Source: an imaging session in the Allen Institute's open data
# When the pattern vanishes, visual cortex pauses

In this mouse, the most widely shared event in visual cortex came when a stimulus ended. A striped pattern appearing on the screen excited some neurons and suppressed others, and their summed activity could stay almost level. When the pattern disappeared, at least three quarters of about two thousand neurons dimmed on average, at every depth and in two cortical areas. A sixth of a second later activity had bounced back, led by the cells the pattern had been holding down.

That pause and rebound matter for the question the experiment was built to ask, which is whether cortex predicts its input. The rebound arrives just as the next stimulus is due, and those cells keep climbing if that stimulus is left out. It therefore looks like anticipation followed by surprise. Most of it appears to be an after-effect of the previous stimulus, and the fast rebound belongs mainly to the resting animal.

## The circuit and the experiment

Primary visual cortex (V1) receives the eye's signals through the thalamus, mainly in its middle layer, layer 4. It exchanges signals with a neighbouring higher visual area, the lateromedial area (LM). Both areas were imaged together for 73 minutes, 9.5 times a second, in one adult female mouse. Excitatory and inhibitory neurons alike carried a fast calcium sensor, jGCaMP8s, tethered to ribosomes to keep it in cell bodies. Activity is given as percent change in fluorescence (ΔF/F), and differences as percentage points.

The 931 V1 cells lay at 63, 189, 312 and 398 µm, roughly layers 1, 2/3, 4 and upper 5. The 1,156 LM cells lay at four depths from 67 to 411 µm. The mouse had no task. It stood on a disc and ran for 12% of the session.

Most stimuli were full-screen drifting stripes, or gratings, shown for 0.37 s with 0.33 s of blank screen between them. In a 27-minute oddball block, one "standard" grating appeared 2,134 times. It was occasionally rotated by 45° or 90°, frozen, or omitted, 35 times each. Before and after this block, 14 drift directions came in random order. Later came gratings without gaps, the standard with irregular gaps, a continuous grating, a film of moving patterns, and small patches for mapping receptive fields.

By the usual measures this was a responsive cortex. Some 86% of cells distinguished among the directions, starting about 0.1 s after a grating appeared. Either area alone identified the direction on 89–99% of trials, and 60% of cells repeated their response to the film. All measurements below come from this one session. Mechanisms are inferences, and results from other work are marked as such.

## 1. Most cells pause when a grating ends

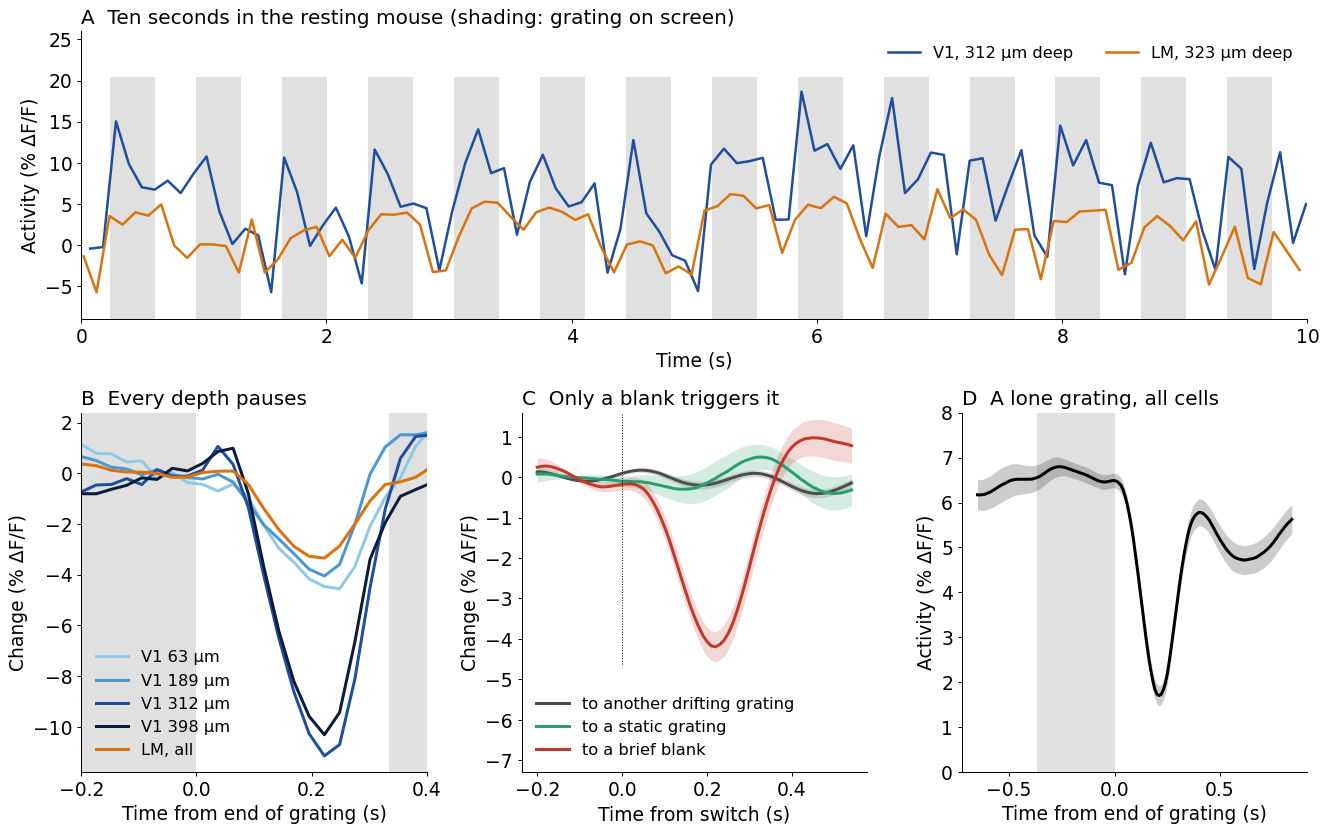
Averaged over some 2,600 gratings in the resting mouse, 2,008 of the 2,087 cells (96%) dimmed significantly after a grating ended, and only 11 brightened. The population dipped after 96% of individual gratings, plainly enough to see without averaging (panel A). The dip reached half its depth at about 0.13 s, bottomed out at 0.22 s and was half recovered by 0.29 s. Firing, as roughly estimated from the calcium signal, fell to about a fifth of its preceding level.

The timing was the same at all eight sites to within about 30 ms, but the size was not (panel B). V1 cells at 312 and 398 µm dropped by 10 and 9 points, those at 189 µm by 3.6, and LM cells by 3.1 on average. The deep V1 cells mainly had more activity to lose: estimated firing fell to a similar 18–29% of its preceding level at six of the eight sites. Differences in image quality with depth may also contribute.

The trigger was the loss of pattern. In a stream of gratings without gaps, a switch to a blank lowered activity by 4.4 points. A switch to another drifting grating or to a stationary one lowered it by 0.2 points or less (panel C). The pause was also more than a response fading away, because mean activity fell well below its level on a blank screen (panel D).

Stray light or a general darkening of the image is an unlikely cause. Cell bodies in layer 1 dimmed ten times more than similarly bright specks in the same image. With the surrounding tissue's signal fully subtracted, 75% of all cells still paused.

Two observations hint at the mechanism. Layer 1 neurons are known to be inhibitory, and all 17 large, bright cells there paused too, so they are unlikely to be imposing the silence. The cortex also stayed responsive. A grating arriving only 0.13 s after the last, as the pause was setting in, brought the cells it excites to 14.7% ΔF/F, against 12.6% after a long gap, although leftover calcium adds to the first figure. Both observations fit a brief withdrawal of excitation better than a clamp of inhibition. My guess is that thalamic input drops out. The thalamus was not recorded, and brief inhibition by deeper interneurons remains possible.

## 2. A grating changes which cells are active

When the standard appeared to the resting mouse after at least 0.85 s of blank screen, mean activity moved from 6.5% to 6.6% ΔF/F, an insignificant change. In the pause it fell to 1.7%. The flat average hid a large exchange: 494 cells (24%) were excited, by 10 points on average, and 573 (27%) were suppressed, by 8. Suppression prevailed in V1, with 325 cells against 221, and reached 43% of cells at its two deeper sites. LM leaned slightly the other way, with 248 suppressed and 273 excited. A fall of about 0.8 points in V1 thus cancelled a rise of about 0.7 in LM.

This balance was measured for one heavily repeated grating, and it is not general. On 16 occasions when the mouse was moving, the same grating raised mean activity by about 3 points. In the random-order blocks, 785 cells were more active during the average grating than during a blank trial, and only 129 showed the reverse. Those blanks followed closely on another grating, before activity had fully recovered.

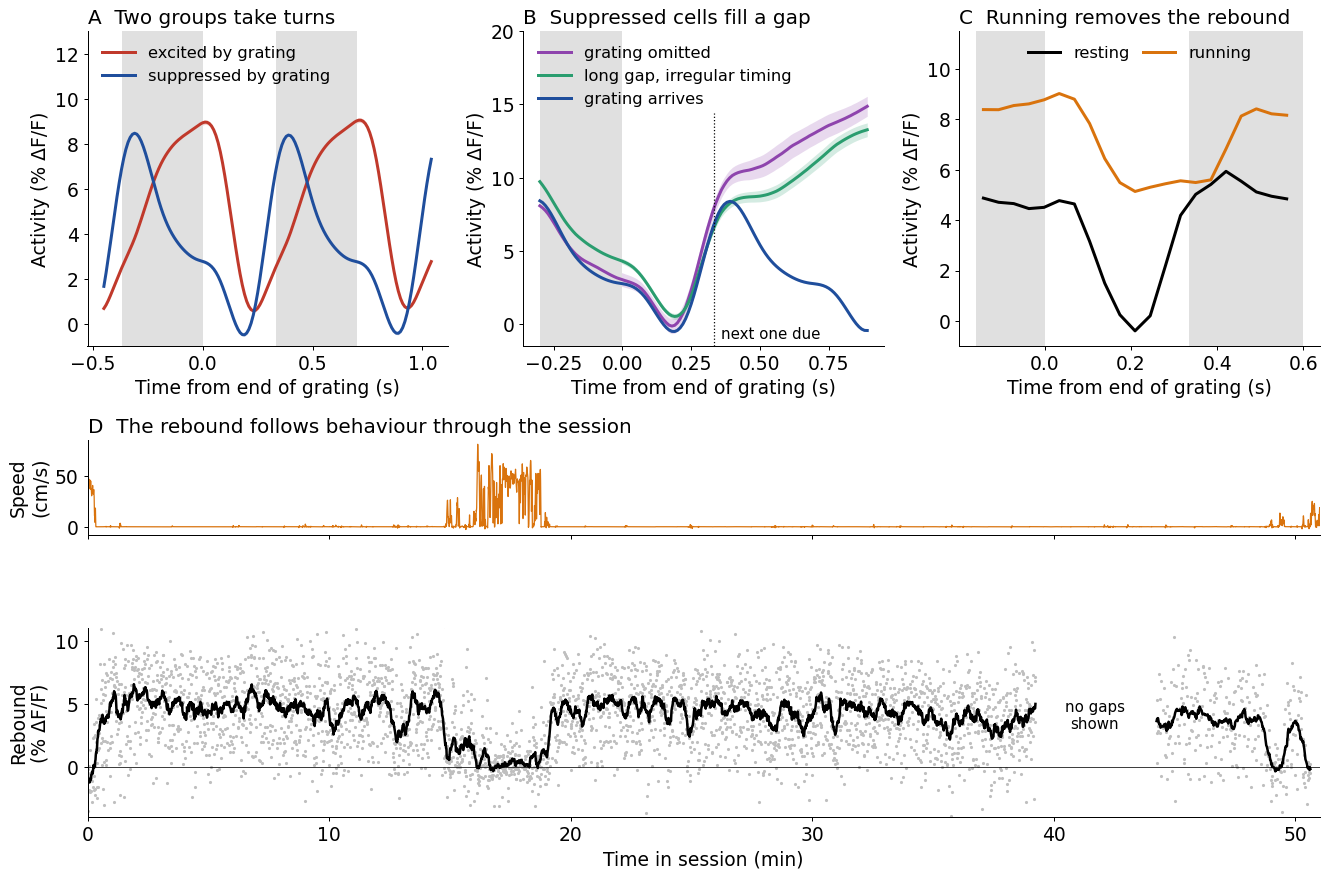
The two groups took turns through the oddball block (panel A). Excited cells climbed during each grating, and both groups fell in the pause. The suppressed cells then surged by 8.6 points in about 0.13 s, against 2.6 for the excited cells, and supplied half of the whole population's rebound. They peaked just after the next grating appeared, which pushed them down again. What looks like a brisk response to the start of one grating is thus largely a response to the end of the one before.

Activity without a stimulus drew partly on the same cells. The session offered only about a minute of suitable blank screen, pieced together from long gaps. There, the strongest shared fluctuation, which carried a tenth of the variance at most, leaned towards the cells that rebounded most (correlations across cells of 0.33 in V1 and 0.39 in LM). It tended to avoid the cells that the standard excited (−0.43 and −0.38), although both links weaken when every cell is given equal weight. Ongoing activity kept only a faint trace of visual tuning. At 312 µm in V1, similarly tuned pairs had a correlation of 0.05, against 0.03 for dissimilar pairs.

The likely picture is a cortex that is busy on a blank screen. A large grating drives the cells tuned to it and recruits inhibition that quiets many of the rest. The rebound is those other cells resuming their activity together.

## 3. The response to a missing grating is mostly a release

When the standard was omitted, 444 cells (21%) were more active than when it appeared. They could be taken for neurons signalling a failed prediction. However, 320 of them belonged to the suppressed group, and only five to the excited group. The cells that represent the standard were not filling it in: they rose by 1 point, against 8.5 when it appeared.

The suppressed cells began rising before the omission could have been detected, and simply continued when no grating came to stop them (panel B above). They did much the same in long gaps of the irregular block, where no grating was due at any fixed moment. They rose by 10.1 points there and by 12.5 during omissions, so ordinary recovery could account for up to four fifths of their rise. The pause itself bottomed out at 0.18–0.22 s whether the gap lasted 0.13 s or 1.5 s. Its clock starts when the previous stimulus ends.

Some room remains for expectation. Across all cells, activity rose by 5.4 points during about 30 resting omissions, against 4.2 in irregular gaps, a modest excess. It rose by only 1.9 and 3.2 points during blanks in the two random-order blocks, where the suppressed cells managed only a third to a half of their omission response. Twenty-five cells, about 1%, individually responded more to omissions than to irregular gaps. These comparisons span different times in the session, and in the random-order blocks different preceding gratings, so they do not isolate a prediction signal.

## 4. Running removes most of the rebound

During running, the population's rebound shrank from 4.7 points to 0.2 (panels C and D above). Activity still fell when a grating ended, by 3.3 points rather than 4.6. It fell from a higher level, however, and then stayed flat until the next grating. The suppressed cells still rose a little, by 2.4 points, while the excited cells went on declining, and estimated firing kept about two fifths of its resting rebound.

Running seems to remove most of the undershoot, leaving little to rebound from. The running cortex stepped down to about the level that the resting cortex reached only after its rebound. In the few long gaps that fell during movement, mean activity likewise stepped down and stayed there, although the suppressed cells still climbed by about 4 points. Only one oddball omission fell during running, too few to say how running affects that response.

The population's rebound vanished in three separate periods of movement, near the start of the session and around minutes 17 and 50, so slow drift cannot explain its loss. During brief halts within the main running bout it was half its resting size. Within 30 s of that bout's end it was back to 4.3 points. The halfway value during halts suggests that arousal matters as well as leg movement, although no pupil measurements were available to check.

Other work has found that visual stimuli can set off 3–5 Hz oscillations in mouse V1 (Einstein and colleagues, 2017), and has tied such rhythms to the loop between thalamus and cortex (Nestvogel and McCormick, 2022). Thalamic cells are known to fire rebound bursts after being hyperpolarised, and arousal depolarises them. The pause and rebound could be one cycle of that process. This is a guess, and the match is imperfect: no clear train of further cycles followed here, and Einstein and colleagues saw their oscillation at both high and low arousal.

## 5. Rare gratings are boosted, and the standard does not wear out

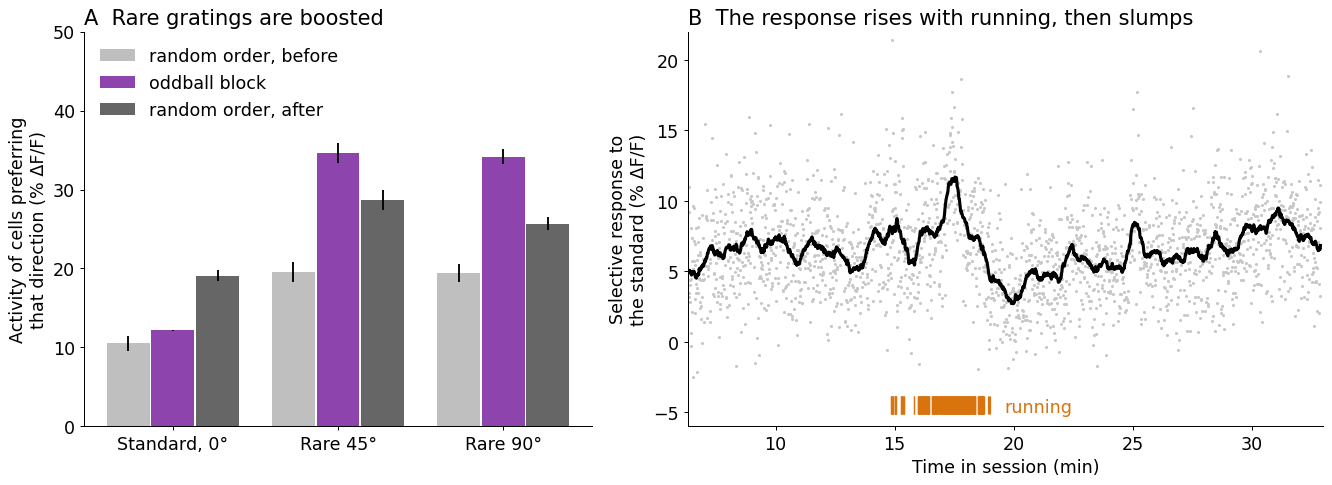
Context did change the responses to gratings that actually appeared (panel A). Cells preferring 45° were 44% more active when that grating was a rare oddball than when it came in random order. Cells preferring 90° were about 50% more active. These figures exclude running and average the two random-order blocks.

The choice of comparison matters, because direction-selective signals were 37% larger in the second random-order block than in the identical first one. Against the later, stronger block, the boosts were still 21% and 33%. The effect on the standard was less secure. Its cells were about a third less active than in the later block, but 16% more active than in the earlier one. Repetition brought no progressive decline, although the general growth could have hidden one. The selective response to the standard, meaning how much more it raised the cells that prefer it than cells preferring roughly perpendicular stripes, was 6.5 points in the first five minutes and 7.6 in the last five.

Electrical recordings in other mice place the oddball boost in the upper layers of V1 (Gallimore, Ricci and Hamm, 2023). Only about seven layer 2/3 cells preferred each oddball here, too few to test that. Against the later block, the 90° oddball gained 63% in LM and 16% in deeper V1. The 45° oddball showed no such order, gaining 19% and 34%.

The boost could reflect feedback that amplifies unexpected input. It could also reflect better-rested synapses, since each oddball was four times rarer than the same grating in random order. Within the random-order blocks, responses hardly depended on whether a similar grating had appeared one or eight trials earlier, which argues against fast fatigue. They were, however, about 12% larger when that grating had been absent for more than 20 s. Each oddball came only every 45 s on average, so recovery from slow adaptation probably supplies part of the boost.

## 6. After running, the visual response slumps

The largest swing in the response to the standard accompanied the mouse's own behaviour (panel B above). The selective response averaged 6.4 points before the main running bout and 8.9 during running, the familiar boost from locomotion. In the 90 s after the mouse settled it fell to 3.7, about 60% of its earlier resting size, and it took a few minutes to recover. Grating-excited cells weakened at all eight sites.

The rebound was already back to normal during this slump, so the two recovered on different timescales, one in seconds and the other in minutes. The slump might be an after-effect of strong activity or of the neuromodulators released during running. A change in the pupil or eyelid could also produce it. It rests on one bout, and is best treated as a lead.

## 7. Some cells want a small stimulus, and some want none

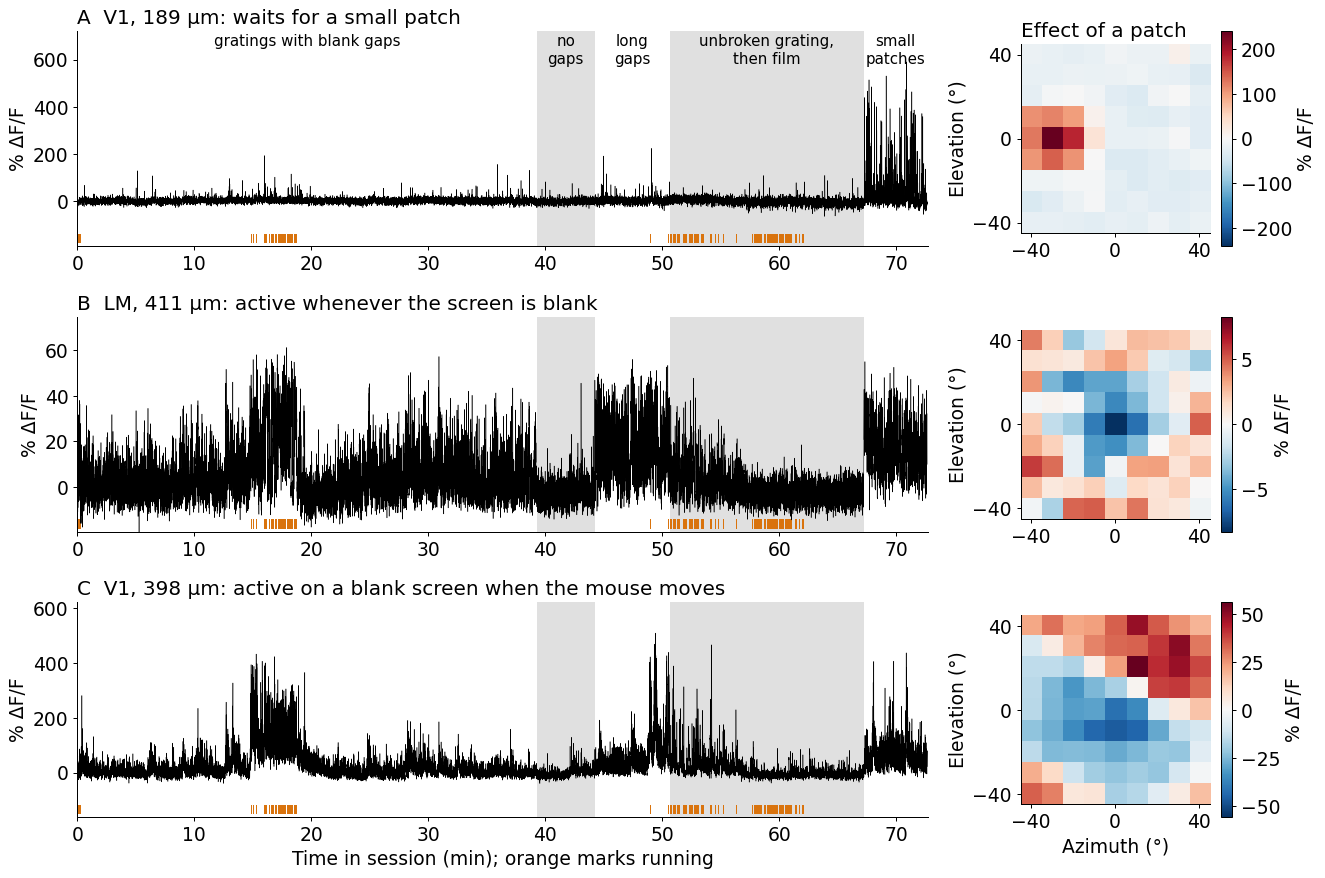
One layer 2/3 cell in V1 was nearly silent for 67 minutes (panel A). Then a 20° patch in the right place drove it to about 290% ΔF/F, where its best full-screen grating had managed about 10%. In all, 77 cells responded strongly to a patch and at least three times more than to any full-screen drifting direction. Of these, 32 lay at this depth, about a tenth of its cells, and V1 at 398 µm held a similar share. Of the 86 layer 2/3 cells in V1 that the full-screen standard suppressed, 62 were excited by a patch. Many apparent lovers of the blank screen are therefore probably ordinary visual cells inhibited by their surround. The patches also had finer, faster-flickering stripes and came last in the session, so size may not be the whole explanation.

Other cells had receptive fields that worked in reverse. A deep LM cell was active whenever the screen was mostly blank, fell quiet during the film, and was turned down by a patch near the screen's centre (panel B). Suppression was the dominant effect of a patch in 144 cells. They made up 14% of cells at the three sites between 312 and 398 µm, against 3% at the four upper sites and 5% at the dim, deepest LM site. One reason may be that deeper cells have more ongoing firing to lose.

The clearest exception to the pause was a large V1 cell at 398 µm that combined blankness with movement (panel C). In the gaps between gratings it climbed from 5% to about 20% ΔF/F at rest, but from 72% to 240% during running. Running during the film left it silent. In other work, interneurons containing the peptide VIP are suppressed by high contrast and active during locomotion (Millman and colleagues, 2020). This cell behaves similarly, but its type is unknown.

## 8. Few cells respond to nothing

Only 4–5% of cells showed no selectivity among gratings, no excitation or suppression by the standard, no reliable film response and no excitatory receptive field. The share rose to about 9% with the surrounding tissue's signal fully subtracted. By the first count, none lay at the two deeper V1 sites. Most were dim, so many were probably just poorly seen. Even so, about three quarters of them dimmed in the pause, though in such faint cells that signal may come from their neighbours. Among cells bright enough to be detected, this session gives little evidence of a large reserve of neurons indifferent to vision, once suppression and small stimuli are counted.

